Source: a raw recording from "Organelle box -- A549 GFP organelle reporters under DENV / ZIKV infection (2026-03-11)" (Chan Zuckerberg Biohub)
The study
Live human A549 lung adenocarcinoma cells, each well carrying one GFP-tagged organelle marker, were imaged in 3D every 6 h by spinning-disk confocal in two uninfected wells, a Dengue virus well and a Zika virus well. The collection allows organelle markers and cell appearance to be compared across these conditions.

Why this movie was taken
It is one of 9 fields from the Zika well (D4) with this marker, not chosen for its content. Left: GFP-tagged RPL36, a ribosome marker, as a maximum projection that may not span the cells' whole depth (gamma 0.7; brightest parts can saturate). Right: label-free phase, one plane, same field. 0.353 µm per pixel. Four frames, at 0, 6, 12 and 18 h after the first; filming began a few hours after virus was added, exact delay and dose not given. No channel shows which cells are infected. Cells can move, divide or detach unseen between frames. Contrast is fixed; bleaching, drift and focus are uncorrected. Fields of one well may overlap and are not independent replicates.

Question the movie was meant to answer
Over 18 h in a Zika-exposed well, do the distribution or brightness of the RPL36 signal, or the cells' number, shape and phase appearance, change or stay the same?

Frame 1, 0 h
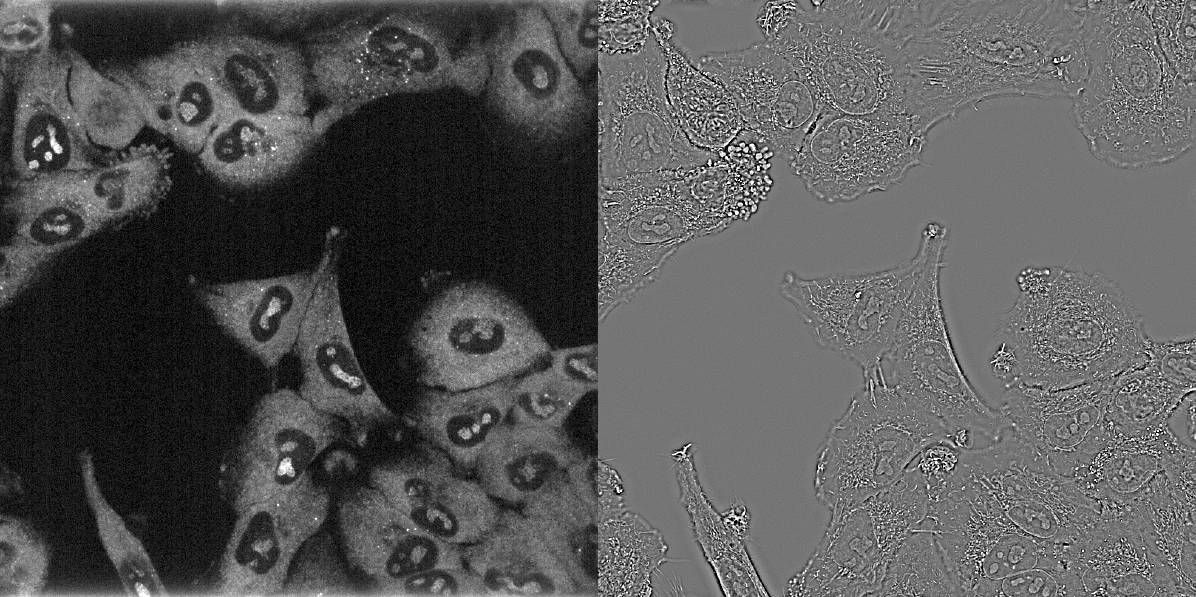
These A549 lung epithelial cells are running ribosome production and protein synthesis, the machinery that Zika's positive-strand RNA genome must borrow. RPL36, a large-subunit protein, is made in the cytoplasm, imported into the nucleus and built into pre-60S particles in the nucleolus, which are then exported to join translating ribosomes. The marker shows both ends of that route: bright nucleoli, a dark nucleoplasm where little RPL36 resides, and an even cytoplasmic haze of ribosomes too small to resolve, perhaps with some unassembled tagged protein. Nucleolar brightness varies from cell to cell, probably through differences in tag expression, ribosome production or depth captured. Several cells also carry bright cytoplasmic puncta of unknown identity.

In other work, Zika replicates on remodelled ER, represses host translation [PMC5225315] and can disrupt nucleoli in neural cells [PMC5709411], so the experiment asks whether this layout or cell health changes over 18 h.

For now most cells look healthy: spread, with thin margins, long adherent tails and clear nucleoli, in patches around open substrate. There are exceptions. One cell in the upper group has a large cluster of bleb-like vesicles at its edge, several others carry small granular clumps at their margins, and a small, granular rounded body with dim RPL36 in the lower group may be dying. Beside the blebbed cell, a compact cell holds nearly even RPL36 with only a faint nuclear dip and no clear nucleolus; it may be entering mitosis, or its nucleus may lie outside the captured depth. Blebbed cells and marginal clumps are also present at this time in both uninfected wells, so they are no sign of virus.

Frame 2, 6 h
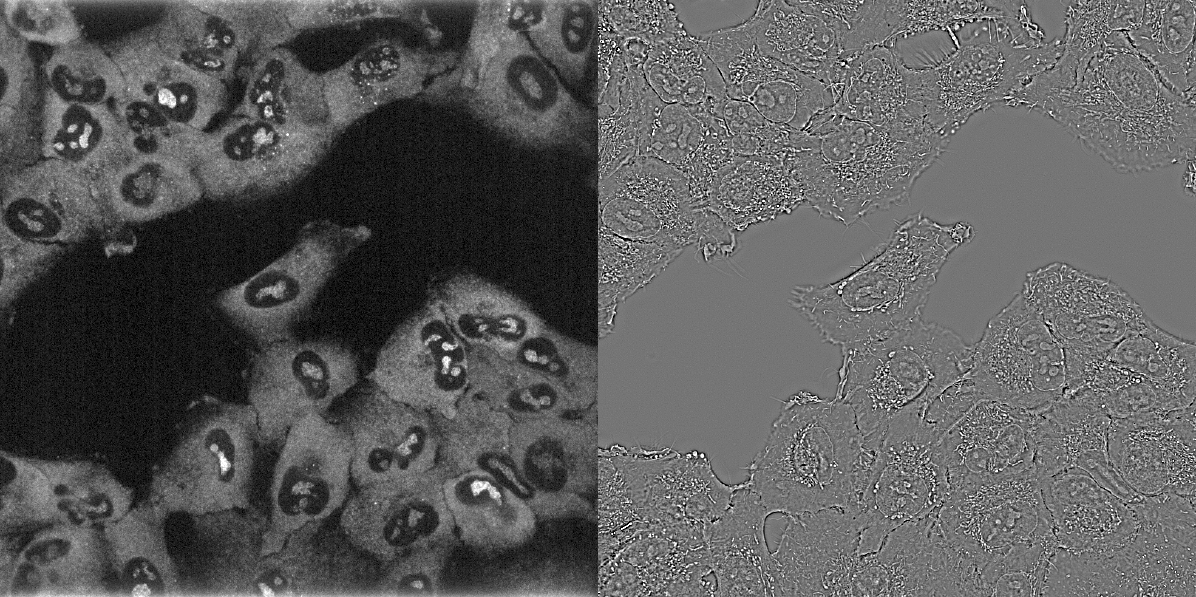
The cells are still migrating and probably proliferating, with ribosome production apparently intact, so no Zika-linked collapse is visible yet. RPL36 remains concentrated in compact nucleoli within dark nucleoplasm, over an even cytoplasmic haze of similar brightness. This argues against widespread nucleolar dispersal or ribosome loss, but it cannot measure translation rate.

The two cells stretched into the gap, probably the same pair now, have reshaped but still touch, their nuclei about 33 µm apart as before. The upper one holds a broad, irregular protrusion, and the other is rounder and spread against its neighbours, with no long tail left in view; which cell is which is uncertain, because the protrusion ends close to where a tail ended at 0 h. Open substrate has fallen from about a third of the field to about a fifth, and both patches look more crowded, with about a quarter more nuclei in view. Division and immigration could both contribute, and no mitosis was caught.

The large bleb cluster has gone, leaving only small ruffles along that edge, so most of that blebbing was probably reversible rather than a step toward death. The rounded body is no longer recognisable; it may have detached, moved or been engulfed. Some nuclei are lobed or have small satellites, but similar shapes existed at 0 h, so they are not clearly a response to virus.

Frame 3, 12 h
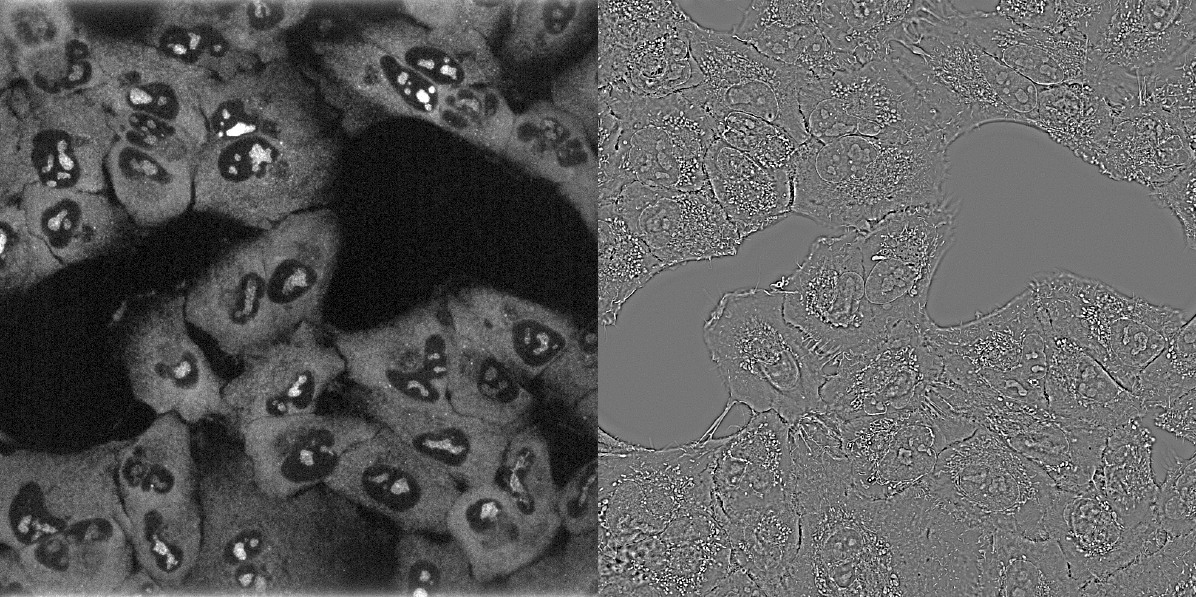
The cells are closing the open substrate by migrating and spreading, still without any common sign of virus-induced damage; bare area is down to about 14% of the field. Two adjoining cells, separated by a thin seam, now sit where the upper gap cell was and reach the upper patch, so a cellular bridge divides the gap. They may be that cell and a neighbour, or its daughters; six hours between frames leaves this open. About 40 nuclei are in view, against about 34 at 6 h, consistent with division, immigration or both.

RPL36 still fills compact, often irregular nucleoli, and the cytoplasmic haze is within a tenth of its earlier level, so ribosome assembly and overall ribosome content show no shared failure. More nucleoli now reach the brightest range, about 16 strong nucleolar patches against 9 at 6 h, most strikingly in the upper patch. That could mean greater ribosome production or more tagged protein, but some uninfected fields brighten similarly, so it is not a Zika signature.

Some cells have dimmer patches beside the nucleus, probably where organelles exclude ribosomes. Zika factories form in such regions in other work, but similar patches existed at 6 h and also occur in uninfected cells. Lobed nuclei also persist in spread, attached cells.

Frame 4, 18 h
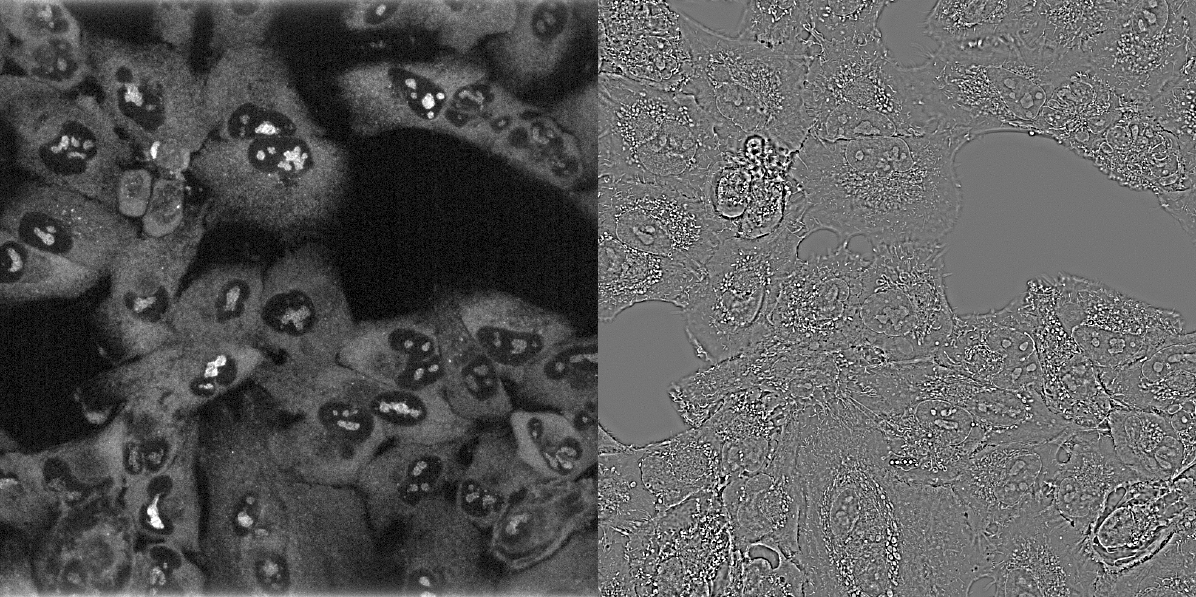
Localised cell damage now appears in a layer that is otherwise still slowly closing its gap. In the upper patch, where compact cells with dimmer nucleoli sat at 12 h, there is a cluster of small bodies with granular, blebbed phase texture. The two clearest are only about 12 µm wide and 17 to 19 µm long, where a compact cell was about 30 µm across. RPL36 in the better-defined one is denser at the rim than in neighbouring cytoplasm, around a dim, speckled core with no clear nucleolus, and a bright clump lies beside them. Apoptotic shrinkage and fragmentation is the likeliest reading; recent division could also round cells and disperse nucleoli, but fits the blebs and small size less well. At the lower right an elongated cell, probably the bright compact one seen there at 12 h, now has strong folded outlines, concentric RPL36 bands and a blurred nucleolus; it may be damaged, or wrapped by a neighbour. A coarsely granular cell in the lower left corner also shows uneven RPL36. Zika can kill cells, but so can culture or imaging stress.

Elsewhere, cells migrate into the gap: the bridge now joins the upper-left patch, and a cell with a satellite nucleus has stretched toward open substrate. Most nucleoli remain compact. The haze over the layer is about 15% dimmer than at 12 h, probably through thinning, bleaching or focus. A drop this large also occurs between frames in an uninfected field, so ribosome loss is not shown.

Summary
A549 cells make RPL36 in the cytoplasm, build it into large ribosomal subunits in nucleoli, and export these for translation, which Zika must borrow. The marker shows bright nucleoli, dark nucleoplasm and a cytoplasmic haze from ribosomes, perhaps with some unassembled tagged protein.

At 0 h, two mostly healthy patches bordered open substrate; one edge was heavily blebbed, several cells carried marginal clumps, one compact cell lacked a clear nucleolus, and one small granular body looked abnormal. By 6 h the bleb cluster had gone, the body was unrecognisable, and about a quarter more nuclei were in view, through division, immigration or both. By 12 h, migrating and spreading cells had bridged the gap, and by 18 h the bridge had widened; bare area fell from about 32% to 22%, 14% and 11%. Most nucleoli stayed compact and distinct throughout.

At 18 h, small, granular, blebbed bodies had replaced compact cells in the upper patch. They lacked clear nucleoli, so apoptosis is likely. A folded, elongated cell at the lower right may also be damaged. The cause of either is unknown.

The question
The movie answers this partly. RPL36 keeps its nucleolar and cytoplasmic distribution in most cells at all four times. More nucleoli are very bright at 12 and 18 h, and the haze is nearly a fifth dimmer at 18 h than at 0 h, but some of the four uninfected fields compared show similar changes. Nuclei in view rise from about 27 to 34 and 40, then stay near 37, and cells change shape as they close the gap, as uninfected cells do. Phase appearance stays largely healthy, except for the localised damage at 18 h.

Four frames of one field, without an infection label, cannot attribute any change to Zika, nor exclude effects in a minority of cells or later. In other work A549 cells given Zika at a multiplicity of 1 began rounding near 24 h and had detached by about 60 h [PMC9431523], so filming may end too early.

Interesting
1. Folded, strongly outlined cells like the one at the lower right also appear in a second field of this Zika well at 18 h, but not in the four uninfected fields at that time. Early cytopathic change could explain this; so could crowding, since both Zika fields are well filled, or cells wrapping one another (low confidence, few cells). Viral antigen and caspase stains at matched density would decide.

2. Lobed nuclei and small satellites recur, including a multi-part nucleus at the upper right at 12 and 18 h. They could be micronuclei from chromosome missegregation, and Zika can produce multipolar spindles in some other cell lines [PMC5303270]. Their presence at 0 h and in uninfected wells favours a culture background (shapes fairly certain, cause unknown). DNA and lamin stains with an infection marker would test this.

3. Bright cytoplasmic RPL36 puncta are prominent at 0 h and roughly halve by 12 and 18 h. They also fall in all four uninfected fields, so virus is not needed. They could be lysosomes degrading ribosomes or tag aggregates that clear as cells settle, or stress granules, although these usually favour small subunits; bleaching or focus could also lower the count. LAMP1 and G3BP1 co-staining and full-depth stacks would test it.

